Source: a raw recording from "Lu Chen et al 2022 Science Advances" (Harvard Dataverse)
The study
Six awake, head-fixed C57 mice on a wheel were each filmed in six sessions, with air, heat or von Frey filament stimuli to the face, and whiskers either intact or trimmed. Brain activity and behaviour were recorded together; the authors' code scores stimuli, whisking and wiping.

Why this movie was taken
It is one of these sessions: mouse c2h4, whiskers trimmed, innocuous hand-delivered air puffs (up to 1 s) to the whisker pad every 20-30 s. A one-photon miniscope images synapsin-GCaMP6f (brighter when calcium rises) in layer 2/3 of barrel cortex, around the C2 barrel. Large left panel: smoothed local dF/F, broad background changes subtracted; black is each pixel's 30th percentile, white +7.7%. Vessel outlines there can come from motion or blood volume. Top right: raw fluorescence, same field, half size. Bottom right: behaviour camera; the tool or a fingertip may enter. 160 frames, 0.2 s each (mean of 4 at 20 Hz), cover 117.0-149.0 s of an 11-min session. Brain panels are rigidly motion-corrected. Puff times were not deposited, whisk cycles are not resolved, camera sync is approximate (sub-second lags unreliable) and pixel size is unknown. The excerpt was not chosen for its content and may be uneventful.

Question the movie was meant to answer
When and where does calcium change in this field, and does it relate to anything visible on the behaviour camera?

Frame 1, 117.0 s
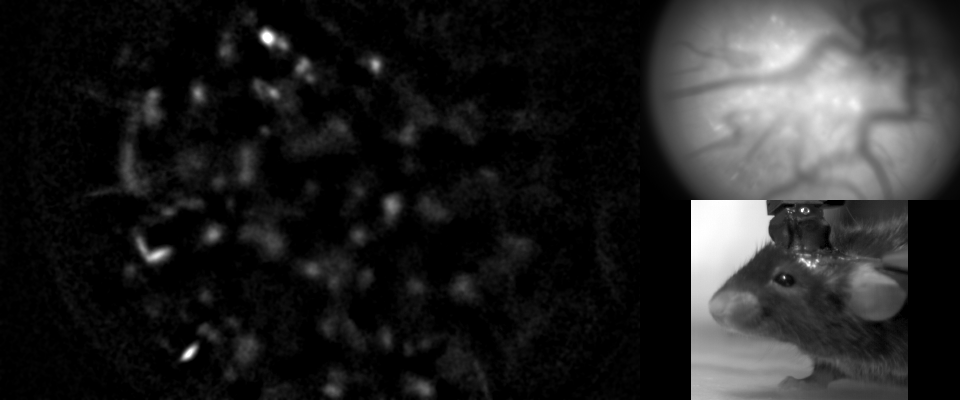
Layer 2/3 neurons around the C2 barrel receive touch signals from the mouse's face: follicle mechanoreceptors excite trigeminal afferents, which relay through brainstem and thalamus to layer 4 and then up to these cells. Firing opens voltage-gated calcium channels, and GCaMP6f brightens as it binds the incoming calcium, then decays over some hundreds of milliseconds, so it reports bursts better than single spikes. In other work, layer 2/3 codes touch sparsely, with few cells strongly active at once, and whisking, locomotion and arousal also modulate it. Here the whiskers are trimmed, so an air puff can act only through stubs, fur and skin, and the session asks which neurons such a gentle input still recruits.

At present the network shows sparse, scattered activity rather than a field-wide response: a few compact spots, probably single somata or tight clusters, stand well above their own baselines among many dimmer ones. Broader hazy patches are probably out-of-focus cells and neuropil, while the thin curved or streak-like signals could be vessel edges shifted by motion or blood volume. The mouse stands with its eye open and a forepaw down, with no tool at its face, so this looks like ongoing activity, although one frame cannot exclude decay from an earlier puff.

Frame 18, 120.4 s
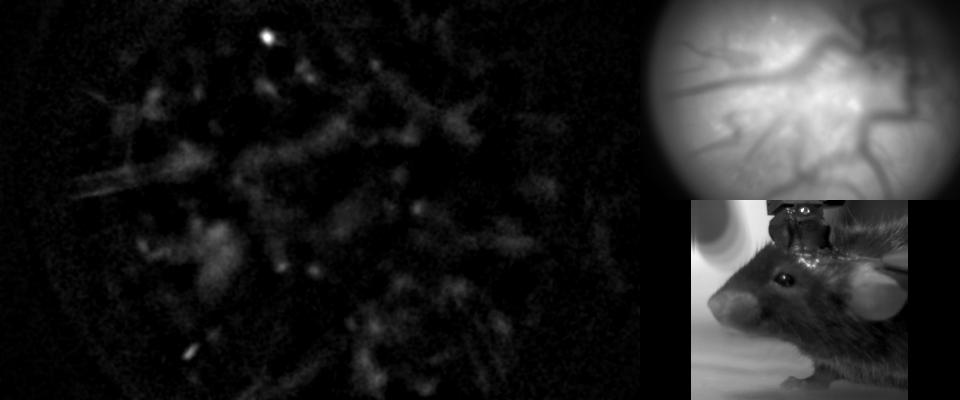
The layer 2/3 network passes through separate, seconds-long calcium events in individual cells, then quiets. One central spot and a close pair below it peak around 117.8-118.4 s and fade by 120.4 s; the two bright sources near the field's edge, at the V-shaped and oval spots, also decline, while the strongest spot persists, probably a cell firing repeatedly. The mouse stays still with no tool near it, so this staggered activity is probably spontaneous.

From about 118 s, faint bands trace the large surface vessels. They are unlikely to be firing: raw fluorescence falls about 4% across vessels and tissue alike from 117.6 to 119.7 s while the vessels are at their narrowest, so less blood absorbing light, set against dimmer surrounding neuropil, would produce them.

A tool or fingertip enters view at 120.2 s, after its shadow has been dimming the face for over half a second, and it sweeps above the snout without visible contact at 120.4 s. A broad hazy patch lights up among the left-hand cells from 120.2 s, where two small spots had appeared by 119.4 s, and field-wide fluorescence starts rising by 120.0 s. The patch's size suggests pooled neuropil and out-of-focus somata. It begins before the object reaches the whisker pad, so approach, arousal or coincidence explains its start better than the puff does.

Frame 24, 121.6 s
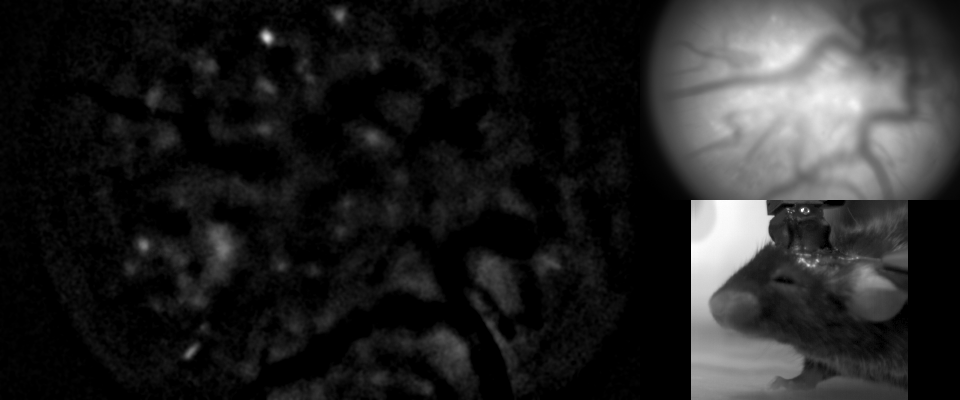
The mouse now gets what is probably the puff and responds with a protective reflex. The tool or fingertip holds over the whisker pad from 120.6 to 121.2 s, though contact and airflow cannot be seen. The eyelid shuts by 121.2 s and is still nearly closed at 121.6 s, after the object withdraws, and the ear, neck fur and foreleg move with it, so the response is more than a blink. Such blinks are known to run through a brainstem loop from trigeminal afferents to facial motor neurons, without needing cortex.

In barrel cortex, the left-hand patch peaks near 120.8 s, before the blink, and then fades, while raw fluorescence across the field completes a rise of about 4-5%. A few compact sources join at different times, one at the top edge from 120.8 s and one above centre by 121.2 s, suggesting sparse recruitment. The strongest cell was already active, so it is not evidence of a response.

After lid closure, the bright vessel bands vanish and large vessels turn dark. The vessels lose light in the raw fluorescence faster than the tissue around them, and they begin to widen, so more blood absorbing light is the likelier cause than a neuropil rise; touch, arousal and movement remain entangled as its trigger.

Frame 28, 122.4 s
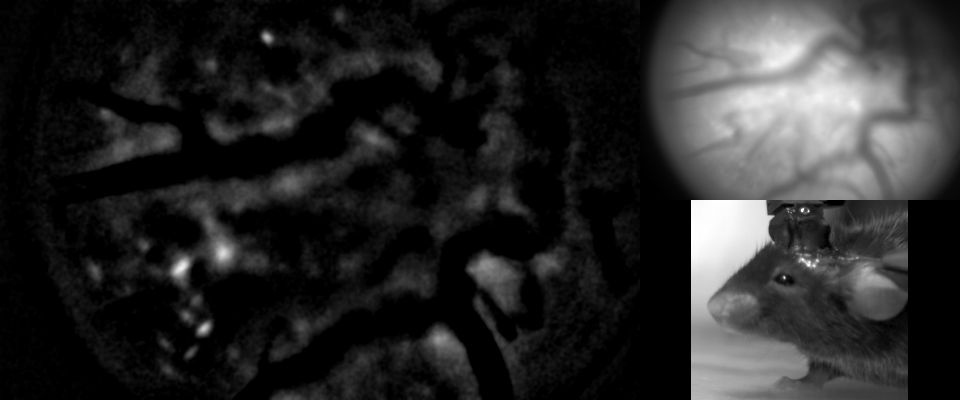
The mouse recovers from its blink while a local group of barrel-cortex neurons becomes more active. The eye is open again by about 122.0 s, and the whisker pad and forepaw change posture, so self-generated movement, possibly whisking, could now add to any input from the puff.

In the left-hand patch, the hazy signal sharpens into a compact focus. A neighbouring source appears at 121.8 s and climbs through 122.4 s, and another below them brightens by 122.0 s. Meanwhile a small source just to their left fades and the strong cell near the top dims, so this is not a uniform gain in brightness. Rising more than a second after the object arrived, these cells probably reflect continued firing or movement- and arousal-related drive rather than the first touch volley.

The large vessels darken progressively and also widen, while raw fluorescence falls over them but hardly changes in the tissue between. Dilation fits this best, since a larger blood column absorbs more light; even brief body movements are known to raise cortical blood volume in awake mice [PMC8802326]. The brighter tissue along the vessel edges is therefore mostly contrast against the vessels, not evidence of local firing.

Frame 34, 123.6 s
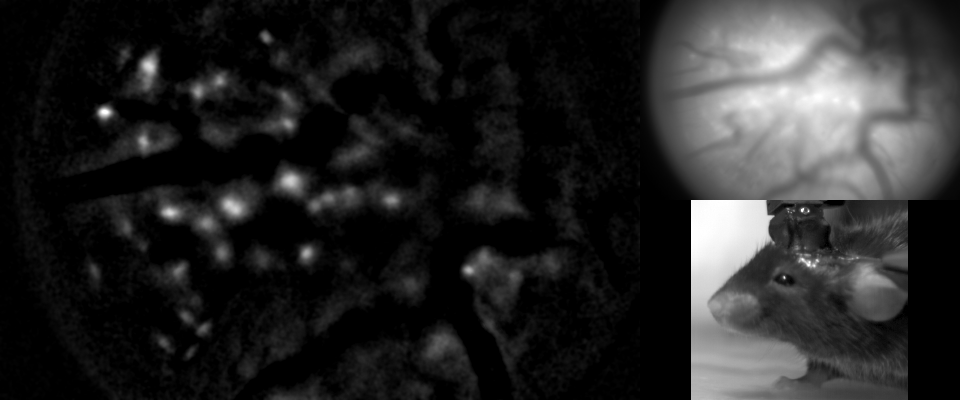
Barrel cortex now switches to a different active ensemble rather than simply calming down after the blink. From about 122.4-122.8 s, a dozen or so compact sources, probably somata or small clusters, emerge within a few tenths of a second of each other on both sides of the long vessel, and most climb through 123.6 s. The two left-hand sources that dominated at 122.4 s peak by 122.6 s and then fade, and the strong cell near the top keeps dimming, so a uniform gain change cannot explain this. Small bright points also appear mid-field in the raw fluorescence, supporting real calcium entry.

The steady rise suggests repeated firing, with GCaMP6f summing the bursts. It begins about a second after the object withdrew, too late for a first touch volley. The mouse keeps its eye open but is not still: its back and neck fur, ear and foreleg shift again from about 123.0 s. That movement follows the ensemble's onset, so it could sustain these cells but probably did not start them; the earlier startle, recurrent cortical activity, arousal or unresolved whisking are all possible drives.

The large vessels are widest near 122.8 s, by roughly a tenth to a fifth, and then begin to narrow, so dilation is subsiding while individual cells rise.

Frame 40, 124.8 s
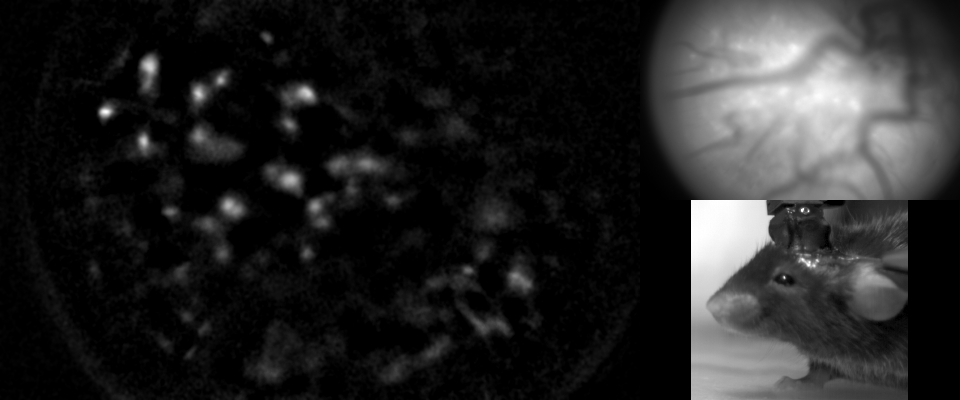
The ensemble that assembled after the blink now splits, with cells below the long vessel winding down while those above it climb further. Several sources below the vessel, including the leftmost and the lower isolated spot, fade steadily from 123.6 s. The brightest central one holds until about 124.2 s and then dims slowly. GCaMP6f should lose much of its signal within this time if firing stopped, so the central cell and the pair beside it probably keep firing at a falling rate.

Above the vessel, three bright sources at the upper left keep rising and peak only at about 124.2-124.4 s. Another source nearer the centre emerges from about 124.2 s and overtakes its fading neighbour by 124.8 s, while a nearby pair stays active. A dimmer spot also appears beside the central cell. This staggered turnover suggests continuing local activity, with no new touch and only the small body shift that ended by 123.6 s to explain it.

The dark large vessels largely lose their contrast with the tissue by 124.8 s as they narrow back toward their earlier width, so the dilation has mostly reversed while cellular activity outlasts it. Residual streaks at lower right probably follow vessel edges.

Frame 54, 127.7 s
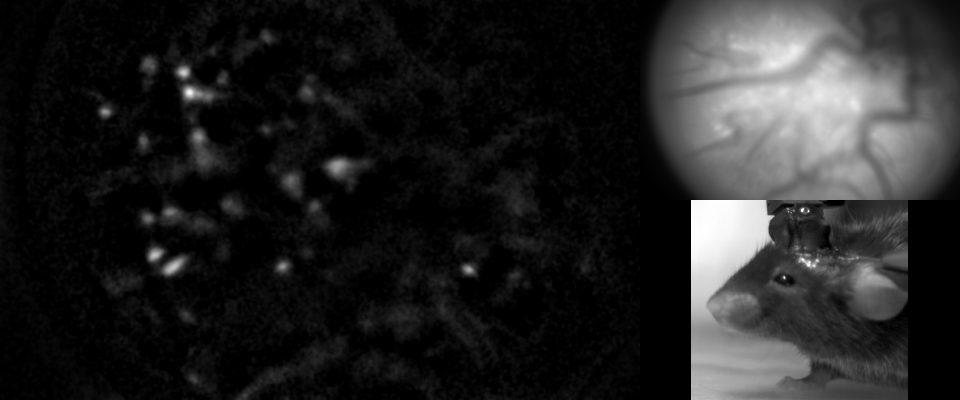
Barrel cortex keeps replacing its active neurons while the post-blink ensemble decays, so the overall quieting hides brief new events. The central cell and its neighbours dim gradually from about 125.3 s, consistent with falling firing rates. Meanwhile, at least two sources at the left, below the long vessel, flare by 125.9 s, and another below the central cell peaks near 126.3 s and still keeps over half its brightness at 127.7 s. In slices, GCaMP6f loses half its signal within about 0.3 s of a five-spike burst [PMC5138832], so this cell probably tapered its firing rather than giving one short burst.

A later set brightens by 127.7 s: two adjacent sources above the vessel, an elongated one beside the still-active lower-left cell, and an isolated one far to the right. The upper and lower-left sources have matching bright points in the raw fluorescence, supporting real calcium entry.

The mouse holds still with its eye open and no tool in view. About six seconds after the probable puff, this staggered firing is probably ongoing cortical activity, though unresolved whisking or lingering arousal could contribute. The faint lower streaks still look vascular.

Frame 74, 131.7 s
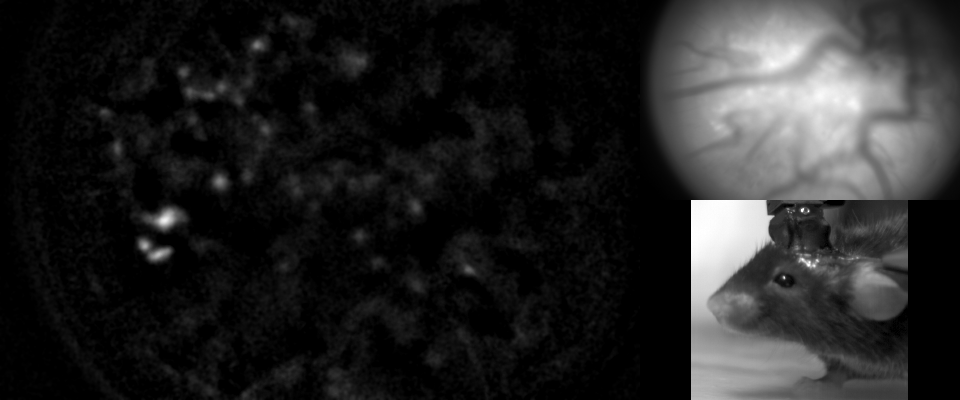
Barrel cortex concentrates its activity into a small local group as the scattered ensemble runs down. The mouse squints partly at 127.9 s, with small shifts of its ear, whisker pad and body fur until about 129 s, and raw fluorescence rises about 2% field-wide; two sources in the right half flash for under a second at about 128.3 s. The central cell, the sources above the long vessel and the isolated far-right cell all dim over several seconds. A round source below the vessel appears by 128.9 s, peaks about a second later and then slowly declines.

The lower-left pair fades until 129.7 s, then re-brightens from 129.9 s together with a new neighbour. The rebound indicates fresh calcium entry, not slow decay, and the near-simultaneous onset suggests shared input or mutual excitation. The neighbour keeps climbing to 131.7 s. No tool is in view and the last movement ended about a second earlier, so this group may be internally driven, with lingering arousal an alternative.

Vessel bands return by 130.3 s while the mouse is still. From 131.1 s its snout, eye opening and foreleg shift, raw fluorescence climbs over 4% field-wide by 131.7 s, and the bands vanish, consistent with movement or arousal driving neuropil first and blood volume after it.

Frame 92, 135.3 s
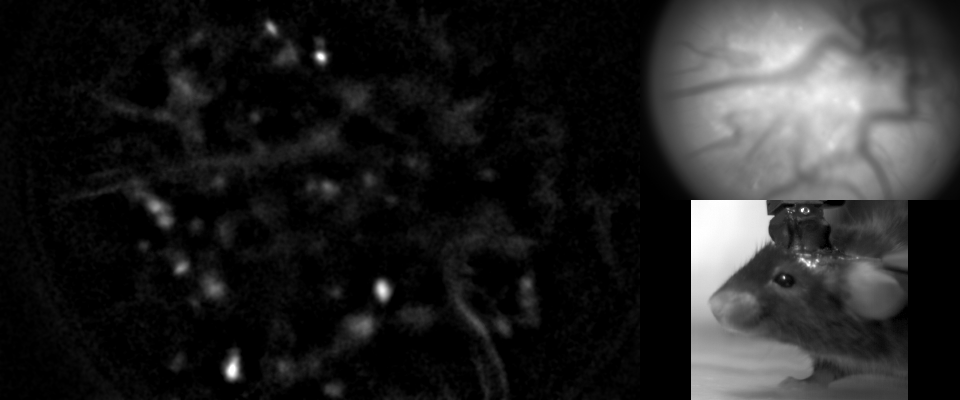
Barrel cortex recruits another scattered ensemble, this time with no tool in view and no blink. The mouse keeps shifting its foreleg and body fur until about 133.7 s, and the large vessels darken and widen modestly, most at 132.5 s. Compact sources rise alongside from about 131.9 s: a central cluster below the long vessel, a far-right cell, two near the top edge and one beside the lower vessel. This resembles the post-blink sequence, which strengthens movement or arousal as drivers of that earlier ensemble, although unresolved whisking remains possible.

The cells then diverge. The far-right source fades after 133.1 s and the central one after 133.3 s, while the lower-vessel source and one top cell climb until about 134 s and stay bright, suggesting sustained firing. In the lower-left group, the lower two cells fade as an elongated neighbour joins the upper one by 133.5 s. A source near the bottom edge appears later, peaking around 134.9 s. From about 134.9 s, the left-hand cell that flared after the blink starts to brighten again, with no puff in view.

Vessel bands return by 135.3 s, as the vessels narrow again, and in that moment the mouse's ear and body move once more.

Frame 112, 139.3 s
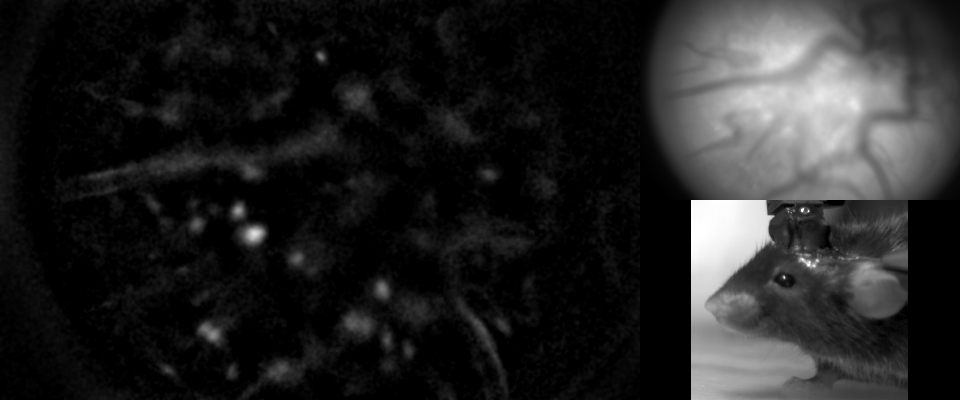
Barrel cortex hands activity from the previous ensemble to a local group in the left half of the field, below the long vessel, without a new puff in view. The mouse moves its ear, neck and body at 135.3-135.7 s, and the left-hand cell that had flared after the blink peaks again at about 135.9 s. This cell therefore does not need a puff to fire, although it had started to brighten slightly before the movement.

The top-edge and bottom-edge cells dim over several seconds, consistent with falling firing rates, while the lower-vessel cell dims but briefly re-brightens near 138.7 s. Faint haze at 135.7-135.9 s grows into a compact source by 136.7 s, peaks around 138 s and stays bright, longer than one brief burst should last. A smaller neighbour appears by 137.3 s and remains active as this source declines, suggesting related but separate firing. A pair beside the lower-vessel cell is more transient, peaking near 137.1 s, and new sources emerge at the lower left and nearer the centre by 139.3 s. Movement or arousal may have helped to start this group, but after 136 s the mouse is nearly still.

Vessel bands weaken by 136.7 s, about a second after the movement, and return by 137.9 s, fitting a brief dilation.

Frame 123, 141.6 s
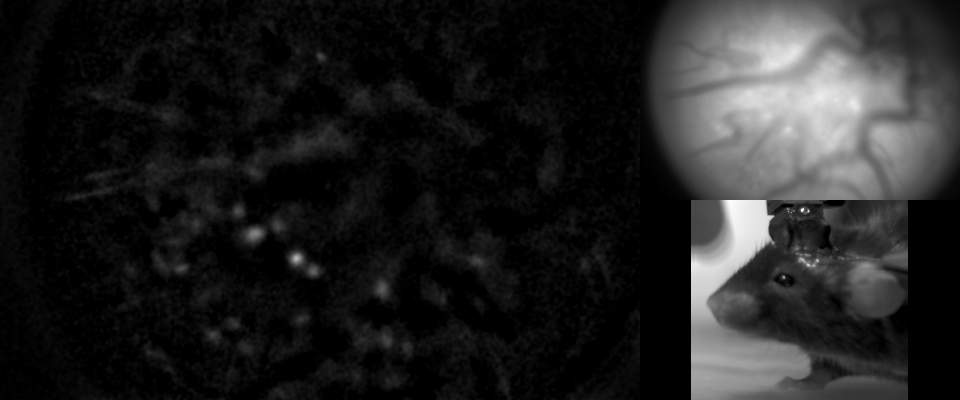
Barrel cortex passes activity along its left-hand local group before the next stimulus arrives. A source just below the earlier dominant cell brightens by 139.7 s and its close neighbour joins by 140.1 s. Farther left, a ring-like cluster also lights up, peaks around 140.1-140.3 s and then fades. The close pair stays bright for over a second, suggesting repeated firing, whereas the cluster behaves more like a brief shared burst. With the mouse still and no object in view, recurrent local excitation is a likely driver, though unresolved whisking remains possible.

The vessel bands weaken by 141.2 s, and a tool or fingertip enters at 141.4 s, above and ahead of the snout, about 21 s after the previous approach, fitting the puff schedule. Its shadow has already been dimming the face, and the ear and neck fur move by 141.6 s while the eye stays open. Raw fluorescence falls nearly 4% across the field from 140.3 to 141.4 s and then turns upward by 141.6 s. The dimming cells thus fade within a general decline, not because a rising background was subtracted, and the upturn could be arousal, movement or anticipation before touch; camera sync cannot settle that order.

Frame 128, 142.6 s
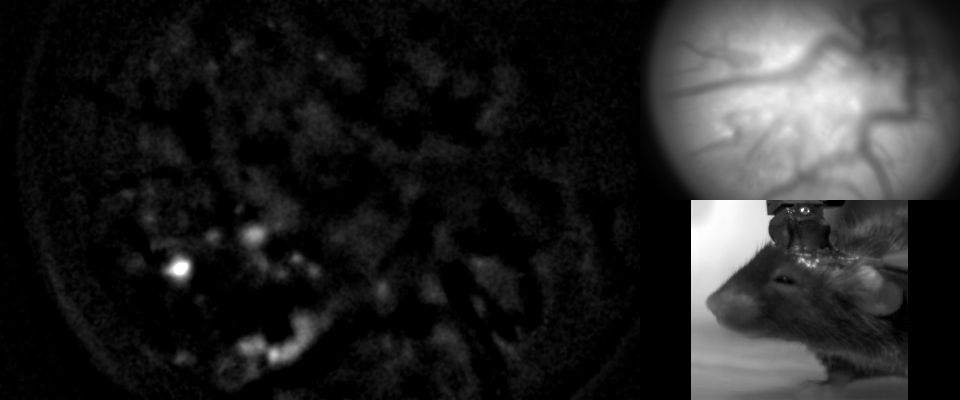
The mouse makes a second, stronger protective response as barrel cortex brightens broadly and recruits a focal group of neurons. The tool or fingertip hovers above the snout by 141.8 s, when the eyelid begins to lower. The eye is nearly shut by 142.0 s, the ear folds back and the foreleg pulls back by 142.2 s, and the lid starts reopening by 142.6 s, as the object leaves. A puff is probable, though airflow is not visible.

Raw fluorescence jumps about 8% over vessels and tissue alike from 141.4 to 142.2 s, the largest field-wide change so far. It probably reflects pooled neuropil calcium, which the local display subtracts. Within it, a compact source at the edge of the earlier ring-like cluster brightens from 141.8 s and climbs steeply to 142.6 s, suggesting repeated firing. The same cell flared after the first blink, so it is a candidate for touch drive, but it also flared near 135.9 s without a puff, so movement or arousal may suffice. A lower source peaks near 142.0 s, and the close pair dims.

A crescent grows along the lower vessel. It brightens in the raw fluorescence before the vessels widen, so part of it is probably calcium. The upper vessel bands disappear between 142.2 and 142.6 s, again after the blink.

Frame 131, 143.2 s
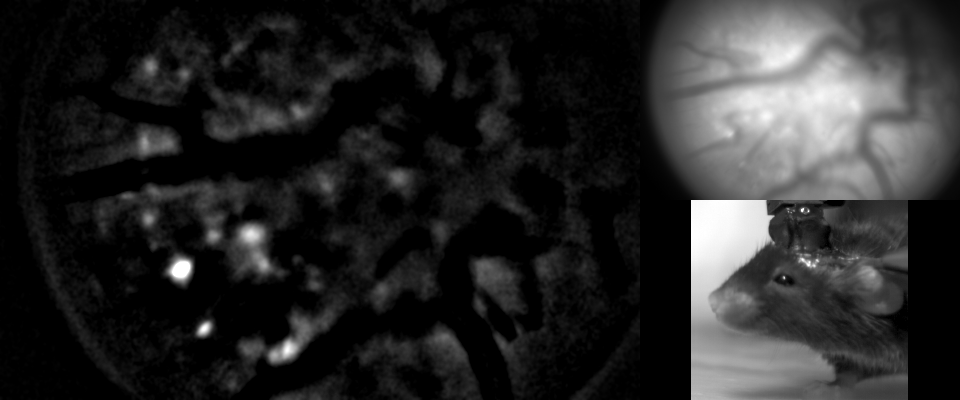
Barrel cortex broadens its response as the mouse recovers from the blink, with the eye open again by 143.0 s and no object in view. The focal cell sits at the display's ceiling, but its raw fluorescence, which is not clipped, keeps rising to about 143.2 s, so continued firing is likely. Below it, a second compact source emerges at 142.8 s and climbs steeply through 143.2 s, a second or more after the approach, which suits continued local excitation or movement-related drive better than a first touch volley. This cell also flared beside the focal cell after the first blink. The crescent by the lower vessel contracts to a compact spot that keeps brightening, probably a cell within more diffuse signal.

From 142.8 s the large vessels darken sharply and widen, while raw fluorescence falls over the vessels and stays fairly steady in the tissue between them. This repeats the first post-blink sequence at a similar size and a faster pace. Dilation, with more blood absorbing light, explains it better than a neuropil rise, and its delay of a second or so after the movement suits a vascular response. Faint sources appearing above and below the long vessel may be early members of another late ensemble, though vessel-edge contrast could inflate them.

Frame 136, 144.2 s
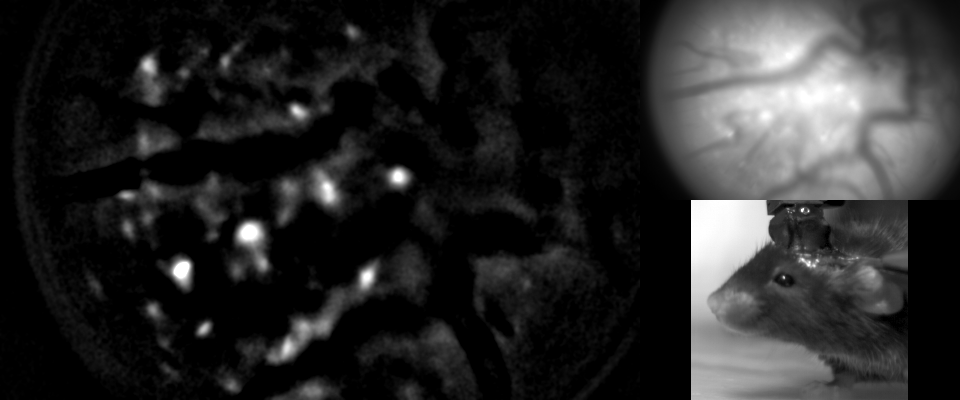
Barrel cortex now assembles a second late ensemble after the blink, and the faint sources of the last note prove to be its early members. The round cell below the long vessel climbs steadily past the display's ceiling. Two sources nearer the field's centre and one just above the vessel also rise throughout, and another emerges beside the lower vessel from 143.6 s and brightens quickly. Bright points strengthen mid-field in the raw fluorescence, supporting real calcium entry. Meanwhile the haze among the right-hand vessels fades and the vessels pass their widest point at about 143.5 s, so blood volume alone cannot explain the rise.

Turnover continues: the earlier focal cell holds a plateau until about 143.8 s and then begins to fall behind the display's ceiling, its lower companion dims after about 143.6 s, and so does the source just below the round cell.

The mouse keeps its eye open, with no object in view, but its ear and neck fur move slightly near 143.6 s. As after the first blink, this ensemble builds about two seconds after the approach, suggesting a recurring late phase driven by recurrent activity, arousal or movement, including unresolved whisking; two trials cannot separate these.

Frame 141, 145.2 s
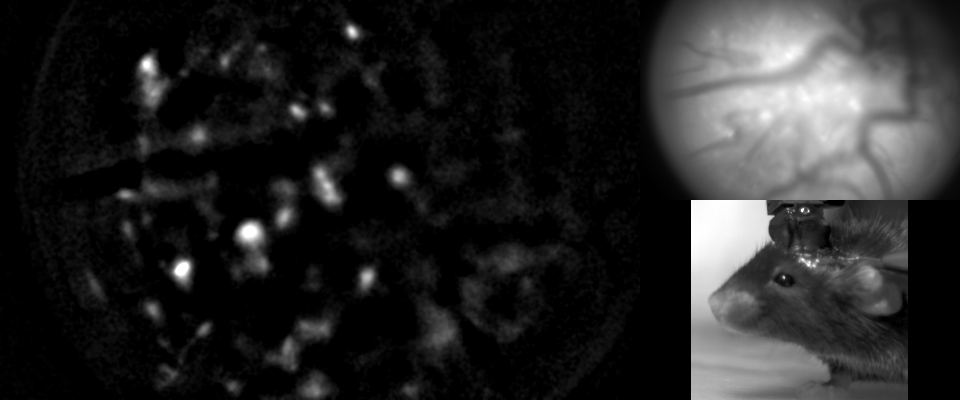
The second late ensemble passes its peak, and its members diverge. The cell beside the lower vessel is brightest near 144.4 s and then fades steadily, as does the isolated cell nearest the field's centre, consistent with falling firing rates and GCaMP6f decay. The display clips the round and focal cells, but the raw fluorescence separates them: the round cell holds a plateau to about 145 s, so it probably keeps firing, while the focal cell loses about a fifth of its signal. The elongated source between the round cell and the centre resolves into two abutting spots as its upper end brightens while its lower end dims, suggesting two neighbouring cells.

Recruitment continues above the long vessel: one source joins its bright neighbour by 144.6 s, another appears farther left by 145.0 s, and a top-edge cell brightens. The mouse's body fur and ear move at 144.4-144.6 s, and field-wide raw fluorescence peaks at 144.8 s, about 4% above its level at 143.6 s, so movement or arousal may help to sustain this phase alongside recurrent activity.

The large vessels lose contrast and the lower vessel-edge band fades as the dilation reverses. A diffuse ring among the right-hand vessels, clearest near 144.8 s, is too large for one cell and probably belongs to this vascular or neuropil change.

